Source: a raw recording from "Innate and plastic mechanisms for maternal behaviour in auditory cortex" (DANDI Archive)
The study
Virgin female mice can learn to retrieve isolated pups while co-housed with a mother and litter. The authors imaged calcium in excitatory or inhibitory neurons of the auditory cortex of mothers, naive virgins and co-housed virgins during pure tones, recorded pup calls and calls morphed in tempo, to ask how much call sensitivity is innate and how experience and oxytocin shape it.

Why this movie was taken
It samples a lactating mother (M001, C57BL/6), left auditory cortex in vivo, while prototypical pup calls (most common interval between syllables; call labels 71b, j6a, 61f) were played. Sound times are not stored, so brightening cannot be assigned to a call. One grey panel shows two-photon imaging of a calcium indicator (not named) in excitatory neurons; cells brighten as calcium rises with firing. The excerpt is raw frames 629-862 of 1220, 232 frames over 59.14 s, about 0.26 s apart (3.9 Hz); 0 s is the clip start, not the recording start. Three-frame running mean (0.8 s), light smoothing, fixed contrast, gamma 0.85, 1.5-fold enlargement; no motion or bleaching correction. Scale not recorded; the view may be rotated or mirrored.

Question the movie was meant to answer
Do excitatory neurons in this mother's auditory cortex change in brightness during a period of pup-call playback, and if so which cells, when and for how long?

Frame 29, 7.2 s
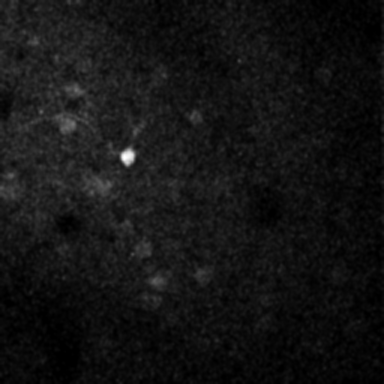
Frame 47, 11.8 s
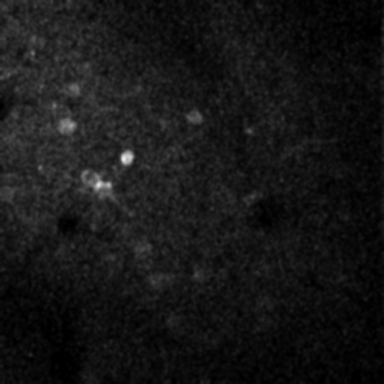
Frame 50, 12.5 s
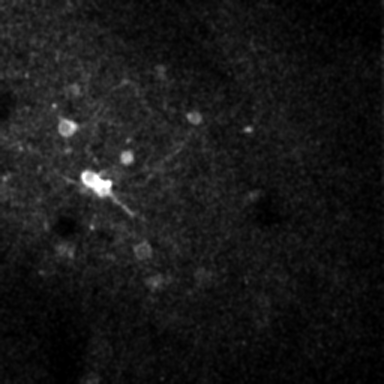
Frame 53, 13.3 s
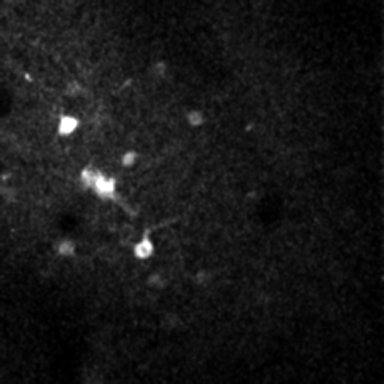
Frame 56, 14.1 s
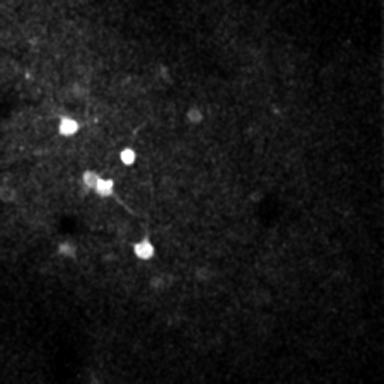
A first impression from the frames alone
A small neurite point and the distant third soma light up in the same episodes, twice with a similar order. Seen: the point is lit at about 3.3-4.9, 17.4-20.2, 29.4-32.0 and 40.5-42.5 s. Each episode overlaps or closely follows a burst of the third soma (about 1.5, 18, 28.5 and 40-43 s). In two episodes another point, between it and the lobed pair, appears first with the third soma (1.5 and 28.4-28.7 s). The edge point follows (3.3 and 29.4 s), and the area of the vessel-side patch brightens near the end. Notes treated these points as isolated or possible refocusing. Inference: they could be boutons or dendritic segments of the third cell, or part of a loosely ordered ensemble. A faint point close by near 12.5-13.3 s, when the third soma is dim, and repeated visits to one focal plane could explain some of it.

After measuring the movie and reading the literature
Neurite point and distant cell fire together, loosely
In a mother mouse's auditory cortex, a tiny spot that looks like nerve fibre lit up strongly four times, each time close to a burst of one cell far across the view, but it also lit up in another recording while that cell was silent, so the spot is probably not part of that cell.

Three tests this claim needs could not be run: overlap in all 1220 raw frames, timing against the sounds, and tracing the points to a cell. What follows rests on four strong events in one clip and one comparison clip.

A neuron's fine processes can brighten far from its cell body, so a point that flashes with a distant soma could be part of that cell. The first reader saw such a pairing.

The pairing is there. After motion correction the edge point peaks strongly at 3.3, 17.9, 30.0 and 42.0 s, at the same pixel within 1 px. All four lie near a rise of the third soma. A fifth, weak bump at 56.6 s does not. The coincidence is modest: by circular shift p runs from 0.010 to 0.098 with the window, and the trace correlation is r 0.27, p 0.028, or p 0.08 with lags. Vessels and a silent soma do not follow the events, so refocusing is unlikely.

The order is soft. A middle point leads the edge point clearly in 2 of 4 episodes, and the vessel-side patch is clear in 2 of 4. The middle point keeps within 0.3 s of the soma in 4 of 4, two of them faint, and ranks first among 117 spots.

The edge point is probably not part of the third cell. In the tones clip of the same field it has four onsets, three clear and one possibly contaminated by a neighbouring blob, while the soma has none. A soma event one fifth the size of the smallest in the main clip would have been found in 93.5% of trials, though one tenth in only 29.5%. Resting images match at 0.91 around the soma, although its resting contrast was lower. In the main clip the soma's 36 s rise has no edge event, and the largest edge event goes with the smallest of the four soma events. Size is weak evidence, since boutons of one neuron can differ over 10-fold. The middle point also fires once in tones without the soma, so its ownership is open.

I infer processes of different neurons sharing some episodes; the cause is untested. Such coupling is ordinary: 17.9% of 553 distant pairs here pass p<=0.05, and 8.3-11.4% in four other movies.

Averaging over 0.8 s blurs the lags and widens overlap but cannot create separate spots; the excerpt may be an unusual minute. The record does not mention this and the paper could not be opened. The nearest opened paper, PMC12685297, describes variable, mixed ensembles of somata. Only this one example is added.

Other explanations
(a) Edge point is a process of the third cell, about 5%. For: 4 of 4 strong events overlap. Against: 3 clear edge events in tones with 0 soma events, no edge event at the soma's 36 s rise, opposite size order. A soma event under about 10% of its smallest main-movie event could have been missed.

(b) Middle point is a process of the third cell, about 20%, counted separately from the edge point. For: best partner among 117 spots, 0-0.3 s lag in 4 of 4. Against: one clear event at 38.9 s in tones with the soma silent, and a bump at 12.0 s in the main movie with no detected soma event.

(c) Repeatable ordered ensemble, about 7%. For: middle point about 1 s before the edge point in 2 of 4 episodes; lagged r 0.69, p 0.009. Against: unclear in the other 2; in tones lagged r 0.10, p 0.72.

(d) Chance overlap after picking one pair from many, about 18%. For: p reaches 0.098 with narrower windows, lagged p 0.08, and 17.9% of pairs here pass p<=0.05. Against: p 0.010-0.044 in the wider windows.

(e) Refocusing or drift, under 5%. Silent structures do not follow the events.

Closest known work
Nearest opened: PMC12685297 (opened at passages). Repeated sounds recruit different sparse ensembles of co-tuned, spatially mixed auditory cortical neurons. Same: distant elements co-active in some episodes and not others. Different: somata, known tone times, no neurite points. What is left as new is one example of a point-soma pair in a mother, which is not a new principle.

PMC6737089 (opened at passages): ensembles of L2/3 and L4 cells active within or in successive imaging windows, variable in size. Same: co-activity over successive frames. Different: somata, population statistics.

PMC6664352 (opened at passages): axonal calcium follows spiking, and boutons of one neuron can differ more than 10-fold. It weakens the size mismatch as evidence against one cell.

PMC5614559 (abstract only): thalamic axons in auditory cortex have locally mixed tuning. Different: labelled thalamic axons.

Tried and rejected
Tests that could not be run: event overlap in all 1220 raw frames, unaveraged lags, alignment to sounds, and tracing of the points to a cell.

Could the processing make the result? The 3-frame mean (0.8 s) spreads each event in time, widens overlap and leaves lags below about 0.5 s unresolved, but cannot make a separate spot light up. The shifted traces carry the same averaging. Light smoothing acts over about 1 px, far less than the distance between point and soma. The excerpt (232 of 1220 frames) could have caught an unusual minute. The view is a single plane, with no motion correction before mine.

A focus index from two vessels and a silent soma did not follow the events.

An onset rhythm of the other somata reached only p 0.054, so no stimulus clock was recovered. Their population onset did not predict the edge point (r 0.17, p 0.33) or the third soma (r -0.05, p 0.69).

Whole-image seed maps showed no fibre joining the third soma to either point. The same maps do recover soma (72,88) in the main movie and lobe A in tones for the edge seed.

A wide coincidence window alone (p 0.014-0.019) was replaced by eight windows.

